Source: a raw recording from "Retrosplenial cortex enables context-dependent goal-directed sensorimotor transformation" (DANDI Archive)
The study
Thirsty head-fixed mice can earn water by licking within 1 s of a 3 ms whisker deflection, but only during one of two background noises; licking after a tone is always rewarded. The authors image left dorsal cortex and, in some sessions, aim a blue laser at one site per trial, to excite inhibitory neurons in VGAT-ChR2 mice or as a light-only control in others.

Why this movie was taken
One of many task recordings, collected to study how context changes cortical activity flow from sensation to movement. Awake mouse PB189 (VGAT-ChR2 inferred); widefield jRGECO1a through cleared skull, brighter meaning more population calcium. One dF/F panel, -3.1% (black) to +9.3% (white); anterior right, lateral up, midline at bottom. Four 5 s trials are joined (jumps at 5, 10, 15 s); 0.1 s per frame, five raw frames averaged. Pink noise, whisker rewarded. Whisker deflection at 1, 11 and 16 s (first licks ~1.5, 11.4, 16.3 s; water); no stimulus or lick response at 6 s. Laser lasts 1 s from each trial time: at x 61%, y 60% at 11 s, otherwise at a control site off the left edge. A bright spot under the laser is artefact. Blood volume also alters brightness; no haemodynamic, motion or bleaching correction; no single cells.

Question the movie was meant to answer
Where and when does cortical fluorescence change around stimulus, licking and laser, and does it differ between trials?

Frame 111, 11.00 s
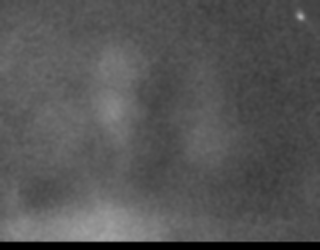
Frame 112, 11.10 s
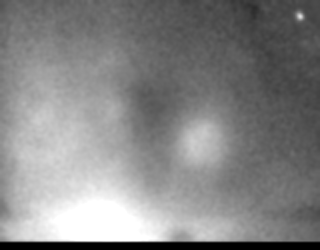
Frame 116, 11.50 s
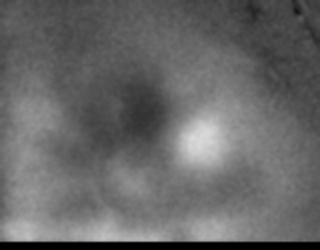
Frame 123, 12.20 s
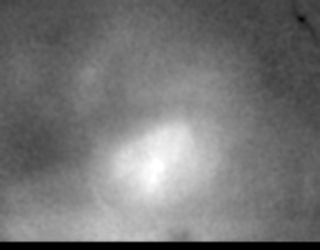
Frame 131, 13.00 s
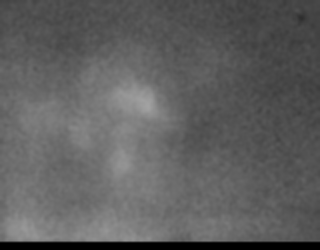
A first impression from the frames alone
Two populations about equally far from the laser respond oppositely during inhibition. While the laser is on, probable whisker somatosensory cortex sinks below baseline. A posteromedial island, probably hindlimb or trunk sensorimotor cortex, is visibly active at 11.5 and 11.9 s. By eye, both lie about the same distance from the laser spot. Simple radial spread of light or inhibition would affect them similarly. The anterior-lateral part of the usual licking burst, close to the target, does not stand out from the artefact, and the full footprint fills only at 12.2 s. Inference: either the remote dip follows specific connections to the silenced site, such as loss of motor-to-sensory excitation, or it is not caused by the laser. The notes treat the zone as one unit and do not use this spared island.

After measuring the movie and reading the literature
Laser dims both spots; only one looks spared
In one laser trial in one mouse, a brain-surface region about 2 mm away went dark while another at a similar distance stayed bright, but compared with two ordinary licking trials both had lost signal, the dark one more and sooner.

The decisive tests could not be run: no other movie has this laser target, no opsin-negative jRGECO1a movie was available, and movement was not recorded in these files. Everything here concerns one laser trial in one mouse, compared with two whisker-hit trials in the same clip.

The picture is real. A region near whisker somatosensory cortex sinks below the display baseline while a posteromedial patch stays bright, both about 2 mm from the laser. The patch is a separate bump, not the edge of the light spot. Relative to its own pre-stimulus level, the patch is up 2.6 points and the other region is down 3.6, so the first reader's description is fair.

Calling these opposite responses to inhibition is not. The animal licked, and licking normally lights up the patch: about 7% in both control hits, against 4.1% under the laser. The other region normally reaches 2-3% and falls to -1.1%. Both are lower than both controls, with or without pre-stimulus subtraction, and also when aligned to the first lick. The darkest loss lies between them, directly behind the laser. When the light stops, both regions rise together, the largest joint step in the clip (rank 1 of 188). As the known light artefact brightens tissue, its removal would not cause this (inference).

Several measurements favour part of the first reading. The whisker-side region loses 1.2-1.6 times more and does so earlier: the patch shows little loss for the first few tenths of a second, though a broad brightening over posterior-medial cortex then may mask it. The brightness gap between them is smaller in two lick trials from another session. Loss at about 2 mm is clearly not radial, peaking behind the target and vanishing toward the midline and front. My earlier idea of a constant subtraction does not survive this check. Other measurements weaken a laser cause: the whisker-side region also darkens spontaneously, and a comparable joint jump occurs without any laser change at frame 90.

So suppression at both sites, unequal and direction-dependent, is the best reading, with uneven licking activity making one look spared. Why the loss has a direction (connections, uneven starting activity, trial variation or the light halo hiding loss in front) is untested.

The source paper already reports site-dependent remote decreases absent without ChR2, and Li et al. showed that silencing spreads through coupled cortex. What remains new is only a single-trial description of direction at this target. Trial averages against matched hits would settle it.

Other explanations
(a) Wiring-specific suppression of whisker S1 with relative sparing of the medial limb zone: supported by the direction dependence and by the dip losing more and earlier; limited because the island also loses about 3 points and one trial cannot separate wiring from trial variation or from uneven activity; 20%. A version with a truly unaffected or excited island is disfavoured, since it is below both control hits. (b) Dip unrelated to the laser: this site is below -0.8% in 21 frames outside the laser, down to black, and 8.9% of those frames are below its laser mean; yet sustained decline during light and the release at light-off favour the laser; 8%. (c) Movement or lick-vigour difference: lick alignment leaves both low, but movement was not available; 4% alone. (d) Light or blood artefact: the blue-light artefact brightens tissue, so its removal should not make both sites jump up; blood is too slow for a 0.1 s jump, but a slow blood contribution is uncorrected; 3%. The broad posterior-medial brightening at frames 112-114 overlaps the island and could hide early loss there.

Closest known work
Nearest: PMC13313688 (opened), same dataset: trial-averaged, site-dependent remote decreases under VGAT-ChR2 inhibition. Left as new: only the single-trial description of direction-dependent loss behind this one target. PMC6892606, Li et al. 2019 (opened): silencing spreads beyond the light, about 1 mm scale, because coupled cortex loses input, with rebound at offset; spikes rather than imaging. PMC10860602 (opened, passages): silencing wM1 axons in wS1 left whisking-related wS1 activity unchanged; it concerns whisking and a different source area, so it cautions against but does not test a motor-to-sensory account here. PMC8285666 (opened, passages): same whisker-to-lick field, widefield activation and tjM1 deactivation, silencing for behaviour. PMC5196025 and PMC10097678 found, not opened.

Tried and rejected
Withdrawn from my first draft: that the loss is a roughly constant subtraction. The control-average fit (slope 0.90, r 0.63) is weak; single-control slopes are 0.55 and 1.12, one control regressed on the other gives 0.53 with intercept 2.95, and the loss ranges from -4.6 to 0 around the same half-ring. Also rejected: proportional loss (remaining fractions 0.59 island, 0.23 midway, negative at dip); radial loss; island as laser halo (separate local peak). 
Processing: averaging five raw frames does not create the two regions. Subtracting each pixel's 25th percentile fixes what 'below baseline' means, so the negative sign of the dip depends on it; differences between trials do not, because the same constant cancels. Joining trials leaves pre-stimulus levels unequal (island 1.9, 1.4, 0.6; dip 1.7, 2.5, 1.5), hence the baseline-subtracted check. Choosing one excerpt of four trials can make a single-trial pattern look typical. 
Tests needed but not possible here: many trials at this target, opsin-negative jRGECO1a at this target, movement data, spikes at both sites. Searches found no closer direction-resolved map.

